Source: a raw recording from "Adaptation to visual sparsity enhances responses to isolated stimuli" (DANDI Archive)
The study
The authors image genetically targeted optic-lobe neurons of living, head-fixed flies by two-photon microscopy during light and dark patterns. They ask how ON (brightening) and OFF (darkening) pathway neurons adapt to stimulus sparsity, that is, whether contrast changes are rare and isolated or dense. The optic lobe has repeating columns; neighbouring columns serve neighbouring points of the visual field.

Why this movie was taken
It is one of many recordings across flies and cell types, collected to compare responses to different stimulus statistics. Tm1, an OFF-pathway medulla cell, expresses GCaMP6f (brighter = more calcium; R41G07AD/UAS-GC6f; R74G01DBD/+) in a female 2-7 days old. Top: fluorescence. Bottom: difference from each pixel's clip median (grey none, white brighter, black dimmer). One plane; first minute of 15 min; four raw frames averaged per frame, about 0.31 s apart (stated 13 frames/s; the file also carries a conflicting 3). Background subtracted, smoothed; large alignment jumps undone in 31 raw frames; remaining whole-image jumps are not neural. Bleaching uncorrected. Stimulus identity and times, scale and orientation are not recorded; no structures are labelled.

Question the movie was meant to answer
Does Tm1 calcium change during visual stimulation, and if so where, when and in which direction?

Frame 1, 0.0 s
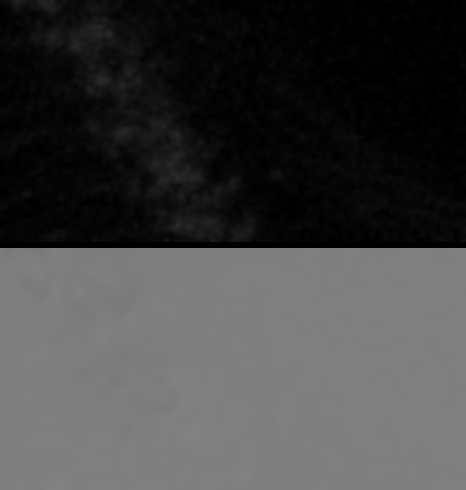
Tm1 neurons carry news of darkening through the fly's optic lobe, roughly one cell per column, so a row of Tm1 cells maps a strip of visual space. From other work, photoreceptors release histamine in light and inhibit the lamina cell L2. When light falls, L2 is released from inhibition and excites Tm1 dendrites in the medulla. Tm1 then depolarizes, calcium enters through voltage-gated channels, and its lobula terminals release acetylcholine onto T5, the OFF motion detector. GCaMP6f reports that calcium, with a decay of a few tenths of a second that blurs fast signals. The experiment probes how these responses adjust when contrast changes are rare or dense.

Here the labelled neurites form a dim, patchy oblique band, probably a neuropil layer where arbors or terminals of many neighbouring columns lie side by side; which layer cannot be told, and single cells are not resolved. The Tm1 population is close to its typical calcium level for this minute: the difference view is almost flat, with only slight dimming in patches along the band, which could be noise or slightly lower calcium. No column stands out as active. Because the stimulus is unrecorded, this may be rest or a gap between effective OFF events.

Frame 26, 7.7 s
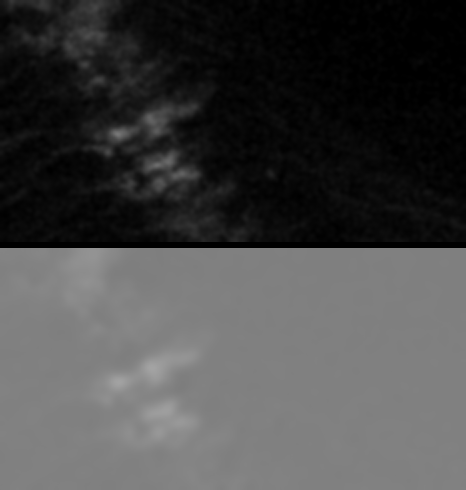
Tm1 cells respond in two strong pulses about two seconds apart, as expected if a dark event reaches many columns at once and then repeats. A weak rise spread along the whole band by 0.6 s, lingered to 3.7 s and ended abruptly at 4.0 s; a small focus shift could contribute. By 4.9 to 5.2 s, calcium rose strongly in several clusters with dimmer stretches between them, and thin neurites beside the band brightened too. Nearly all of it was gone by 6.2 s. A new rise began at one end by 6.5 s and peaked along the band at 7.1 s, in much the same clusters. What remains at 7.7 s is the falling side of this second pulse.

Clusters that rise and fall in place argue against whole-image motion. Probably L2 and other OFF inputs briefly depolarize many columns together, and calcium is cleared once that drive ends. At their peaks the two pulses are similar at one end of the band, while the second is about a third smaller in the brightest middle cluster and less than half at the other end. Lower local contrast or brief adaptation could explain that; without stimulus times these cannot be separated. The streaks crossing the band look like column-sized arbors, so it is more resolvable than I first said.

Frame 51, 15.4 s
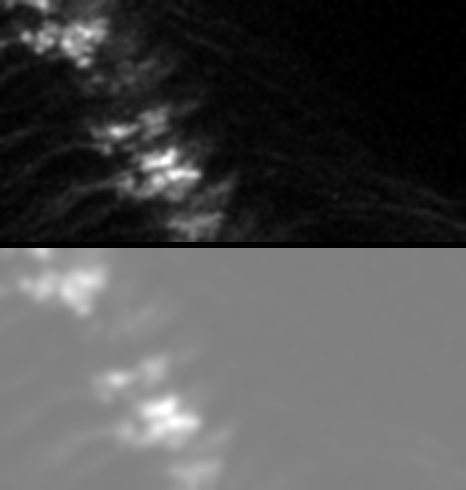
Tm1 cells keep responding in a regular rhythm, and the broad response now is its latest beat rather than the end of a quiet spell. Calcium peaked at about 9.2 s, mostly in one middle cluster, at 11.1 to 11.4 s, at 13.2 to 13.5 s and again from 15.4 s. With the two earlier pulses this gives an interval of about 2.1 s. Between beats most of the excess clears, except that one end of the band and a middle cluster still held a remnant of the strong 13.5 s response at 14.2 s. Much the same clusters take part each time, and the stretch between one end and the middle responds only weakly in every beat.

Such steady timing across the whole band points to a repeated darkening shared by many columns, probably a flash or a fixed pattern switching on and off, although a slow intrinsic rhythm cannot be excluded without stimulus times. Uneven strength could reflect local contrast or how much arbor lies in the plane. Thin neurites on both sides brighten with each strong beat, some leading into active clusters, so depolarization probably spreads along the axons and opens calcium channels there. The 9.2 s response is the weakest, but those at 13.5 and 15.4 s match or exceed the first in most clusters, which argues against progressive adaptation or bleaching.

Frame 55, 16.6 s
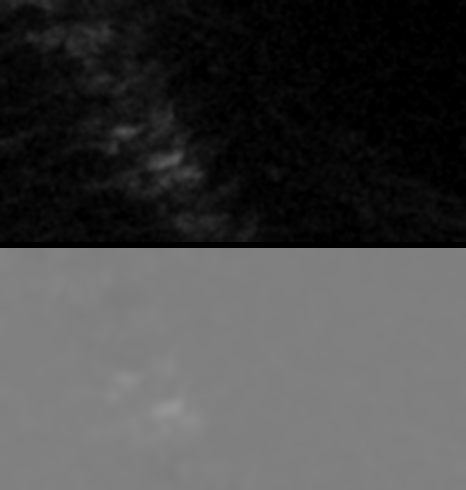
Tm1 cells have lost the drive behind their broad response, and calcium is returning toward baseline across the population. The response held near its peak until about 15.7 s, was falling by 16.0 s, and had lost most of its strength by 16.3 s. Both ends of the band dimmed earlier than the middle clusters, which alone keep a clear small excess at 16.6 s. A curved neurite leading into one middle cluster also stayed visible to 16.3 s, so those cells were probably driven slightly later or harder.

The clusters keep their shapes as they fade, which argues against a focus change. Probably calcium entry stopped soon after 15.7 s, and pumps and buffers then cleared it. A fall over several tenths of a second is close to GCaMP6f's own decay, so calcium itself may have dropped faster. Returning light would silence L2 and end the drive, but L2 and Tm1 signals could also decay during sustained darkness; the missing stimulus times leave both open. No clear undershoot below the median follows.

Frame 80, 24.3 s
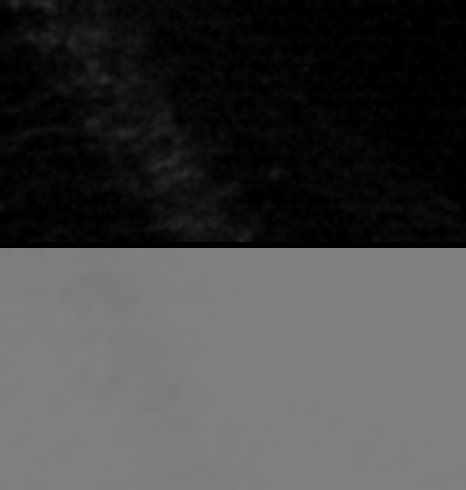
Tm1 cells give one more population-wide calcium response, the seventh in the 2.1 s rhythm, and then the rhythm stops. By 17.5 s the clusters along the band are bright again, about as strongly at one end as in the middle, and neurites on both sides brighten with them. Another darkening shared by many columns is the likely cause. A response this strong, on schedule after six others, argues against lasting depression of Tm1 or its inputs.

By 19.1 s nearly all of it has gone, with the last small excess in the same middle cluster that outlasted the others at 16.6 s. That cluster is also among the brightest at the peak, so stronger drive or more indicator may explain its slow return better than later drive.

From 20.3 to 24.3 s no cluster stands out, and the band sits slightly below its median, about where it was in the first frame. This is probably rest, because frequent activity raises the median. The level eases down a little over these seconds, perhaps as the last calcium clears. No further beat appears, so the repeated OFF drive has probably ended.

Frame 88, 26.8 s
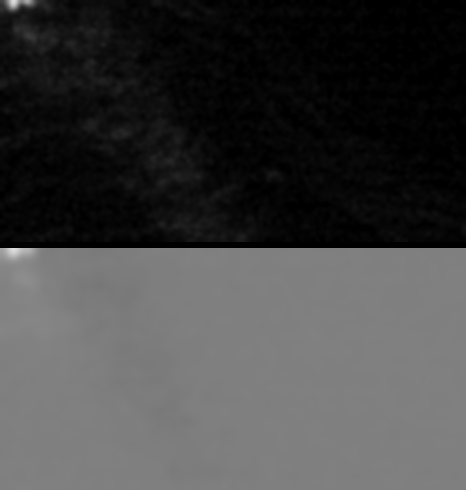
Tm1 cells stay quiet for about two more seconds, then the signal jumps locally at one end of the band. Through 26.5 s no cluster stands out and the band stays slightly below its median. This steady level, with no continuing decline, fits rest without effective OFF input better than progressive bleaching.

At 26.8 s a small patch where that end meets the edge of the field becomes very bright within about 0.3 s, with a much weaker rise in the tissue beside it. The middle clusters do not join. If this is calcium, darkening probably reached only a few columns there, and voltage-gated entry could produce so fast a rise.

I would hold that loosely: the curved neurite beside the band fades and fine texture changes in the same frame, so brain movement or a focus shift may have brought a brighter structure into view. A decay in place over the next few tenths of a second would favour calcium.

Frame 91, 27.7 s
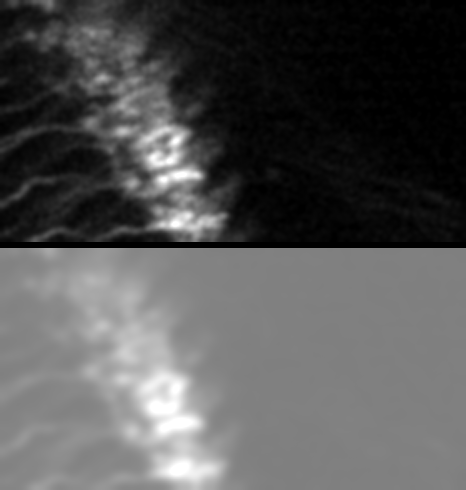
Tm1 cells now fire in order along the band, as expected if a dark edge or bar swept across the strip of visual space they map. The signal at the field edge at 26.8 s was the start of this wave, so I drop the focus-shift reading. By 27.1 s the neighbouring end clusters are bright while the middle is still dark. At 27.4 s the front reaches the middle, and by 27.7 s the middle and far clusters are brightest while the starting end fades.

Each column probably gets its own brief drive from L2 and other OFF inputs. Spread from cell to cell is possible but less likely than a moving stimulus. From other work, Tm1 itself is not direction-selective; T5 compares such staggered inputs to compute direction.

Neurites beside the band brighten in the same order, some before the clusters they appear to approach. Conduction takes milliseconds, so this lead more likely reflects axons of earlier-driven columns crossing the plane, or differing calcium entry.

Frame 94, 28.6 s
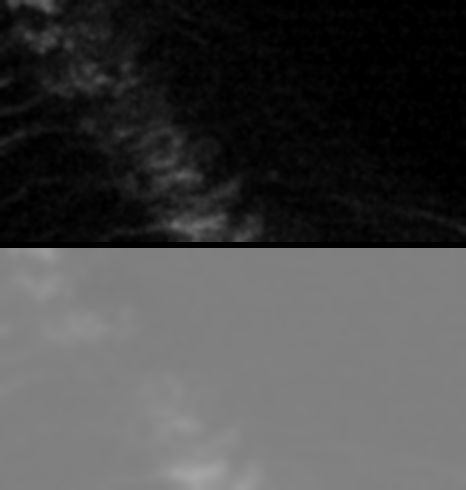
The first wave of Tm1 activity reaches the far end of the band and dies away, and a weaker second one may be starting behind it. At 28.0 s the far-end clusters peak, including one just joining beside them, while the middle is already fading; by 28.6 s only a modest excess remains at the far end. The wave therefore took a little over a second to cross the strip, and each group fell within several tenths of a second, as expected if a dark feature drives each column briefly before calcium is cleared. A thin neurite on the other side of the band brightens only at 28.0 s, probably an axon of late-driven columns.

Meanwhile calcium recovers at the starting end: the edge patch first, its neighbour by 28.3 s, and the next cluster by 28.6 s. This same-direction order suggests a second dark edge or bar, and argues against simple slow decay. Its weakness could reflect lower contrast, brief adaptation, or a response still building.

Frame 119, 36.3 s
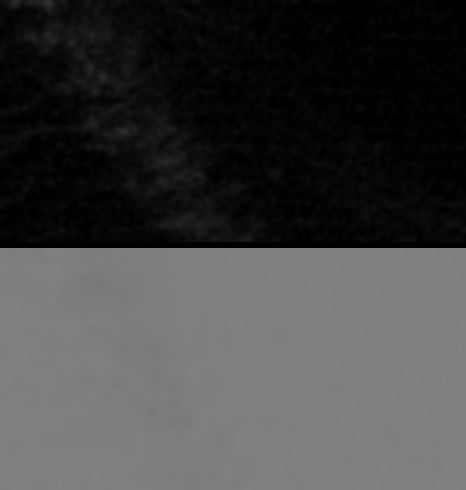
Tm1 cells have gone quiet again, and the second wave I suspected at 28.6 s cannot be confirmed. By 29.8 s the recovering starting end and the lingering far end are both back near baseline, with no cluster active between them. At the first wave's pace, a full-strength follower should have left some excess at the far end by then. The second drive therefore probably faded, or stayed too weak to follow across the strip, though a faster crossing between sampled moments is possible.

Through 36.3 s the band stays at or slightly below its median, and the neurites beside it stay faint. The shallow dimming looks a little clearer from 33.8 s, which could be the last calcium being cleared, slight bleaching or mild inhibition by light.

This silence resembles the one before the wave, so the visual drive probably comes in episodes separated by rest. Without stimulus times, silence cannot be read as adaptation.

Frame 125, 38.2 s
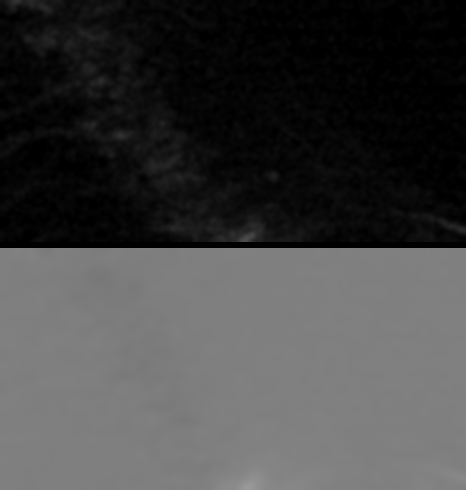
Tm1 cells stay quiet until 37.8 s, then calcium rises at the end of the band where the 27 s wave finished, not where it began. By 38.2 s a patch at the field edge there is clearly brighter, with a fainter halo in the adjoining tissue, while the middle clusters and the opposite end remain at or slightly below their median. A thin neurite well away from the band brightens in the same frame. It also lit up when the 27 s wave reached this end, so it is probably an axon of these columns, although its connection cannot be traced.

The rest of the band keeps its texture, so a local calcium rise is likelier than a focus shift. Darkening has probably reached the columns at this end of the mapped strip first, which could be the start of a sweep in the opposite direction; only ordered activation of the middle and then the other end would show it.

The shallow dimming of the resting band fluctuates without deepening, so bleaching explains it poorly.

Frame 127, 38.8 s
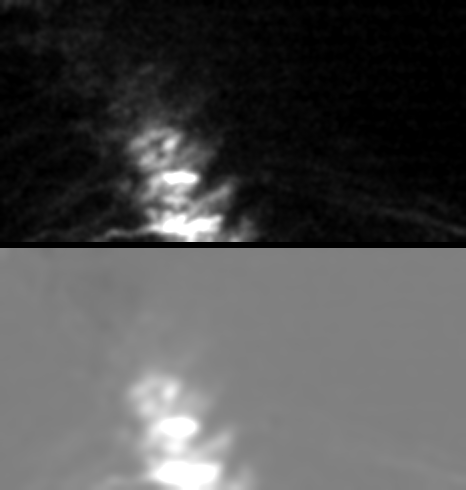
Tm1 cells respond in sequence along the band in the reverse of the 27 s order, so the rise at 38.2 s was the start of a second full-strength wave. By 38.5 s the edge patch and adjoining end clusters are bright. By 38.8 s the next end cluster has strengthened and the front has entered the middle, while the edge patch is already fading. The other end, where the first wave started, remains at or slightly below its median, so a full crossing is not yet shown.

A dark edge or bar is probably crossing the same visual strip in the opposite direction. Reversal argues against activity that spreads along a fixed path in the tissue. Each column's calcium falls behind the front, as expected from brief drive followed by clearance.

The distant neurite is brightest at 38.5 s and dims slightly as the edge patch fades, supporting its link to these first-driven columns. A neurite leading into the end cluster now brightens, probably serving columns driven a little later. This strong recruitment after rest argues against lasting adaptation.

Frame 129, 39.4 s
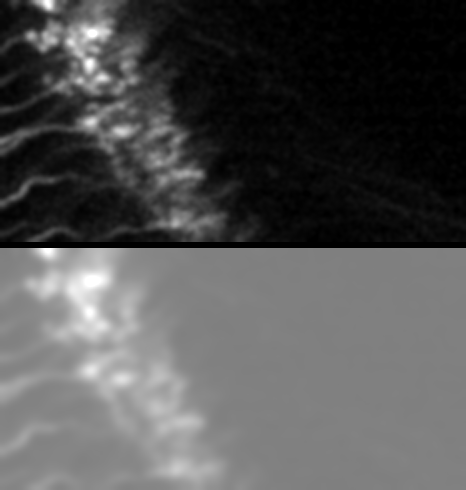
Tm1 activity has now crossed the whole strip, which confirms a second full sweep, running opposite to the first. At 39.1 s calcium is high through the middle and only beginning to rise at the end where the first wave started. By 39.4 s that end is brightest, including the small cluster beside it, while the end that led has lost most of its excess and the middle is fading. Onset to activation of the last end took about 1.2 s, as in the first wave. Matching pace with reversed order is what a dark edge or bar moving back across the same strip would give, and each column seems to respond whichever way it passes.

Neurites entering the band's near side light up in the same order, and one runs directly into an active cluster, so these are probably axons of the cells beside them. A faint neurite on the opposite side appears only now. It was early in the first wave, at 27.1 s, so it probably belongs to columns at this end. The bright points here may be individual varicosities filling with calcium. Full recruitment again argues against lasting adaptation.

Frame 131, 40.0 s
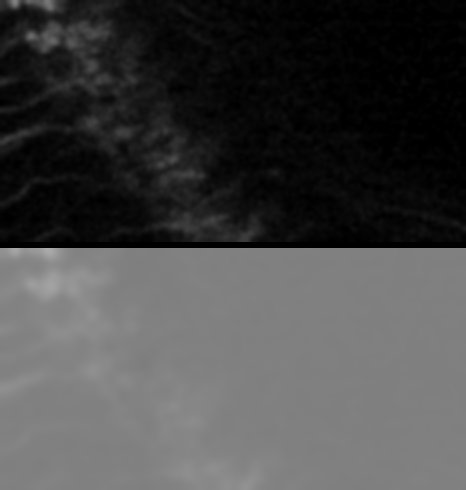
Tm1 cells finish the second sweep in the outermost columns, and calcium then falls across the band. By 39.7 s activity has narrowed to the small cluster beside the last-driven end and the columns at the field edge there, while the rest of that end is already fading. A neurite on the opposite side stays lit with them, probably an axon of these last-driven cells. By 40.0 s only a modest excess remains, consistent with brief drive followed by calcium clearance and GCaMP6f decay. The curved neurite approaching a middle cluster keeps about 37% of its peak, against 17% in the cluster. It had also risen later, so part of it probably belongs to columns driven later; slower clearance in the axon alone would not delay its rise.

At the end that led this sweep, the edge patch faintly brightens again at 39.7 s, about 1.5 s after its onset. The columns that led the first sweep did the same, at the opposite end and with the same delay. A weak second drive behind the front, such as the back edge of a bar or a following contrast change, is therefore plausible, though it does not visibly travel.

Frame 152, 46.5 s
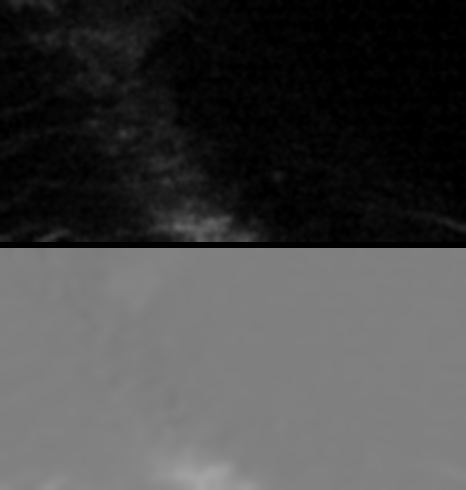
Tm1 cells give only weak local responses for about six seconds, then calcium rises sharply at the end of the band where the second sweep began and the first ended. A faint excess beside the other end and through the middle at 40.6 to 40.9 s has gone by 41.2 s, and the renewed rise at the edge patch has faded without a visible crossing.

From about 43 to 46 s small excesses come and go in separate clusters: along the band's far margin near the last-driven end around 44.3 s, with a trace at the edge patch, and in clusters nearer the middle by 45.8 s. The neurites do not clearly join. Because the clusters change one by one while the tissue stays nearly in place, weak drive to a few columns is likelier than a focus shift.

At 46.5 s the cluster at the end is bright, already more so than the edge patch, and the distant neurite and one beside the band brighten too. Darkening has probably reached these columns again while the middle and the opposite end stay quiet. This comes about 8 s after the last onset, against 11.4 s between the first two, so the drive is not strictly periodic. A third sweep is plausible but not yet shown.

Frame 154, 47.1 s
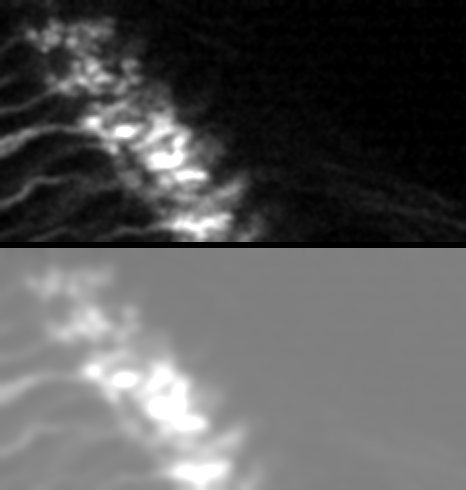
Tm1 cells produce a third sweep along the band, in the same order as the second but crossing it faster. By 46.8 s the starting-end cluster is very bright and middle arbors have joined, earliest along the band's near margin, while the far end is still at or slightly below its median. By 47.1 s the middle is strongest and the far end is clearly rising, about 0.6 s after the first visible response. The second sweep needed more than 0.9 s to reach a similar stage.

The starting cluster has only begun to fade, so more columns are active together. A faster dark edge, or one tilted so that it meets neighbouring columns nearly together, would probably do this; slower calcium clearance alone would not make the far end rise sooner. The near-margin lead, absent in the second sweep, favours a different tilt. Sampling every 0.3 s leaves the exact speed uncertain.

Neurites follow the sequence again: those entering near the starting end are already past their peak at 47.1 s, while the curved neurite into the middle brightens strongly and others near the far end appear, as expected for axons of successively driven cells. The distant neurite is still lit.

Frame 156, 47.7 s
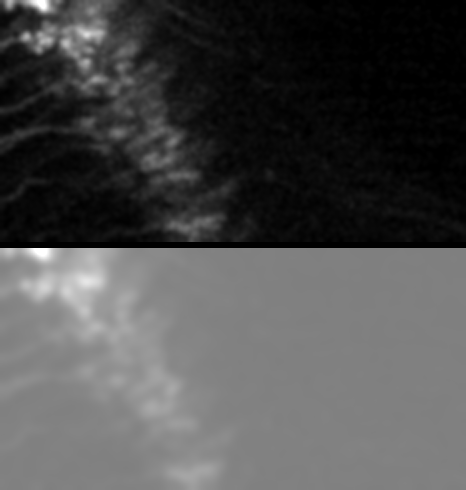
Tm1 cells complete the third sweep: the far end peaks while calcium falls everywhere the front has already passed. By 47.4 s the far-end clusters and the columns at the field edge beyond them are brightest, and the middle and starting end have lost much of their excess. By 47.7 s the far end is fading too, leaving strong activity mainly in those outermost columns. As before, darkening probably drives each column briefly, and clearance plus GCaMP6f decay then produces the trailing fall.

Response times across the band span about 0.7 s, against nearly 1.0 s in the second sweep, so the quicker crossing is not just sampling. The front is also turned by roughly 65 degrees within the tissue. A dark edge or bar moving at a similar speed along another axis of the visual field would explain both, because its path would cut the strip at a different angle.

A faint neurite across the band appears with the far end, as in the second sweep, while the distant one has dimmed strongly. This fits axons of late- and early-driven columns respectively. Strong far-end recruitment again argues against lasting adaptation.

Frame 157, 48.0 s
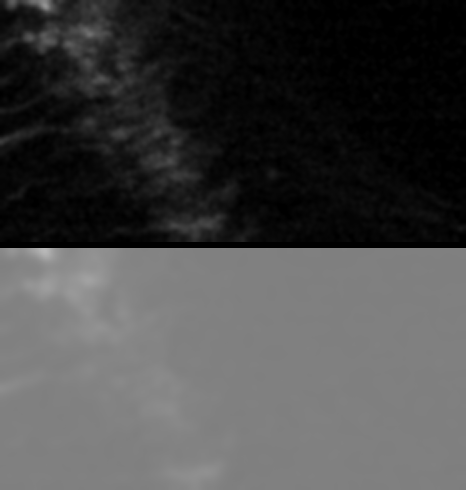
Tm1 cells are ending the third sweep, and calcium is now falling along the whole band with no new front behind it. The outermost columns, driven last, keep the largest excess, but they too have lost much of their signal within about 0.3 s. The clusters hold their shapes as they dim, so calcium clearance blurred by GCaMP6f decay explains this better than a focus change.

The curved neurite stays visible while the middle cluster it approaches has nearly faded, with about 16% of its peak left against 9%. The gap is much smaller than in the second sweep, and this time neurite and cluster peaked together. A fixed, slower clearance in the axon should give a similar lag in every sweep, so an overlapping axon of other columns now looks likelier.

At the starting end, the end cluster keeps a small excess that is only fading, and the edge patch is at its median, whereas at the same stage of the second sweep the patch was faintly rising. The weak second drive behind the front is therefore not reproduced here.

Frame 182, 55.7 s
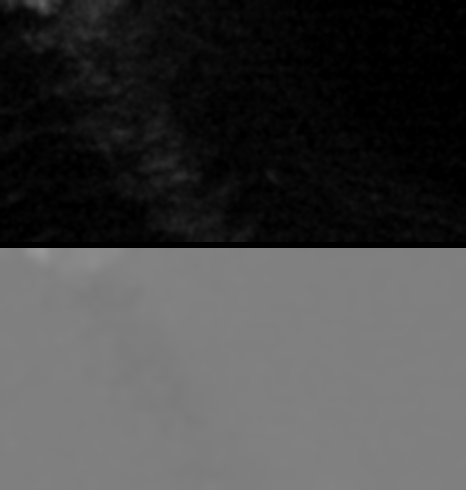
Tm1 cells next respond in a few separate columns rather than in a sweep, then rest, and calcium finally rises at the end of the band where the third sweep finished. The remnants of that sweep are gone by 48.6 s. By 49.2 s two middle clusters stand out, with a brief weak rise at the far field edge. At 50.5 s these two are brighter and a third toward the far end has joined; the starting end rose moderately at 49.8 s and is already fading. Small, separated dark elements probably drive these columns, which include some of those that flickered weakly around 44 to 46 s. The neurites fade meanwhile, so calcium stays mostly in the arbors, or the responding cells' axons lie outside the plane. One cluster forms a bright rim around a dimmer centre, perhaps Tm1 branches surrounding unlabelled processes of their column.

By 51.7 s all have returned to baseline, and the band stays quiet through 54.5 s. At 55.7 s the far end's outermost columns brighten alone. This could begin a sweep in the opposite direction, but the image shifts slightly in the same frame and the neurites weaken, so a focus shift remains possible; activation spreading toward the middle would favour calcium.

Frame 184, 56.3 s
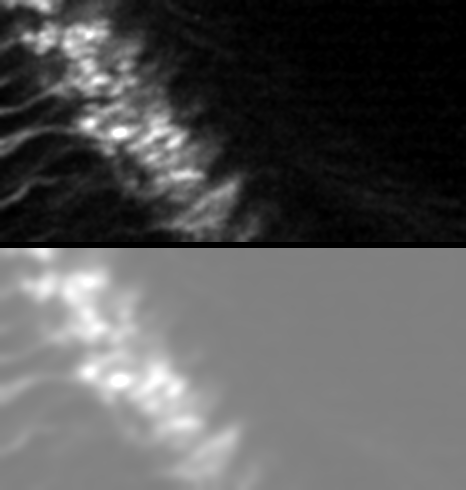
Tm1 cells now respond in the reverse order of the third sweep, so the rise at 55.7 s was calcium and I drop the focus-shift reading. By 56.0 s the clusters at this end are very bright, with calcium grading down through the middle to almost nothing at the opposite end. By 56.3 s the middle is strongest, the opposite end has clearly joined, and the outermost columns that led have begun to fade.

A dark edge or bar probably moves back along the path of the third sweep. The first sweep also started at this end, but there the near margin of the band led, whereas now the far margin is at least as early, so the front is tilted differently and this looks like another direction rather than a repeat. Such variety argues further against activity spreading along a fixed path in the tissue. Strong recruitment each time fits known Tm1 physiology, in which direction is computed downstream in T5.

The faint neurite across the band, late in the second and third sweeps, appears early now as it did in the first, supporting its link to these columns. By 56.3 s the curved neurite and others entering the band's near side are bright too, probably axons of the cells now being driven.

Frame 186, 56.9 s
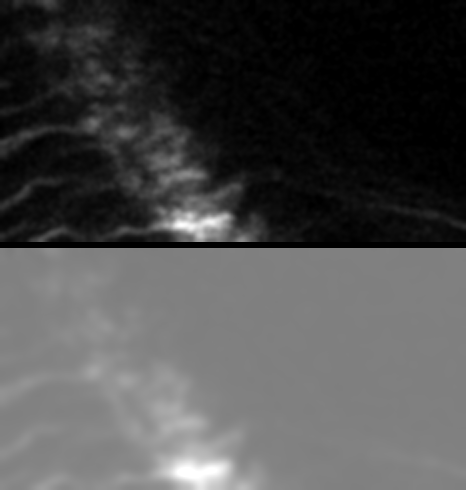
Tm1 cells complete the reverse sweep: calcium reaches the end of the band where the second and third waves began and falls along the path already crossed. By 56.6 s the end cluster is the brightest and the edge patch has joined, while the end that led has lost most of its excess. By 56.9 s even the end cluster is declining and the middle keeps a quarter to two fifths of its peak. Response times span about 0.7 s, as in the third sweep, so a dark edge or bar probably moved back at a similar pace, with each column driven briefly and then clearing its calcium.

The distant neurite, early in the second and third sweeps and late in the first, lights up late here, as does one running straight into the end cluster, so both probably belong to these columns. The curved neurite again keeps its excess longer than the middle cluster, about 47% of its peak against 25% at 56.9 s, but it also peaked a little later. It led that cluster in the first sweep and trailed it in the second. A lag that changes with direction is better explained by an axon of columns at another point in visual space than by slower calcium clearance in the axon.

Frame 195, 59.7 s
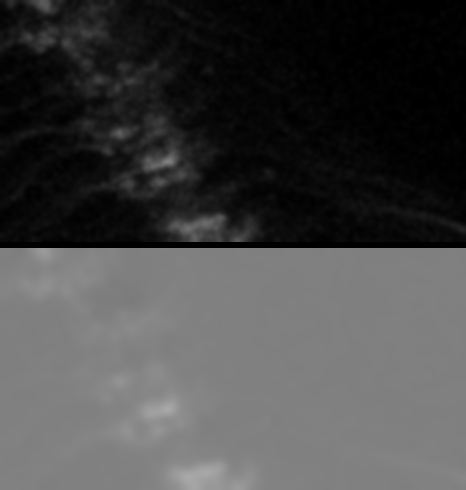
Tm1 cells clear most of the calcium left by the reverse sweep by about 57.5 s, except in the end cluster, then respond together as a patchwork of columns rather than a wave. Weak rises appear in the middle and at both ends at 57.8 s. By 58.2 to 58.5 s two middle clusters and parts of both ends are bright together, while the stretch between the middle and one end is only weakly raised. The active clusters are largely those of the rhythmic pulses before 19 s, and differ from the few columns that responded around 50 s; the rimmed cluster of that time is not ringed now. A similar darkening shared by many columns has probably returned.

The pattern holds with only slow decline until 59.1 s, longer than a single column's response in the sweeps, suggesting sustained or repeated drive. By 59.7 s much of the calcium has cleared, with the same clusters still slightly raised. Whether a rhythm follows cannot be seen.

Neurites entering the middle brighten too, so patchy responses can involve axons. The neurite running into the end cluster does not clearly join, although that cluster is active. This weakens my assignment of it to those columns, unless the plane shifted slightly.

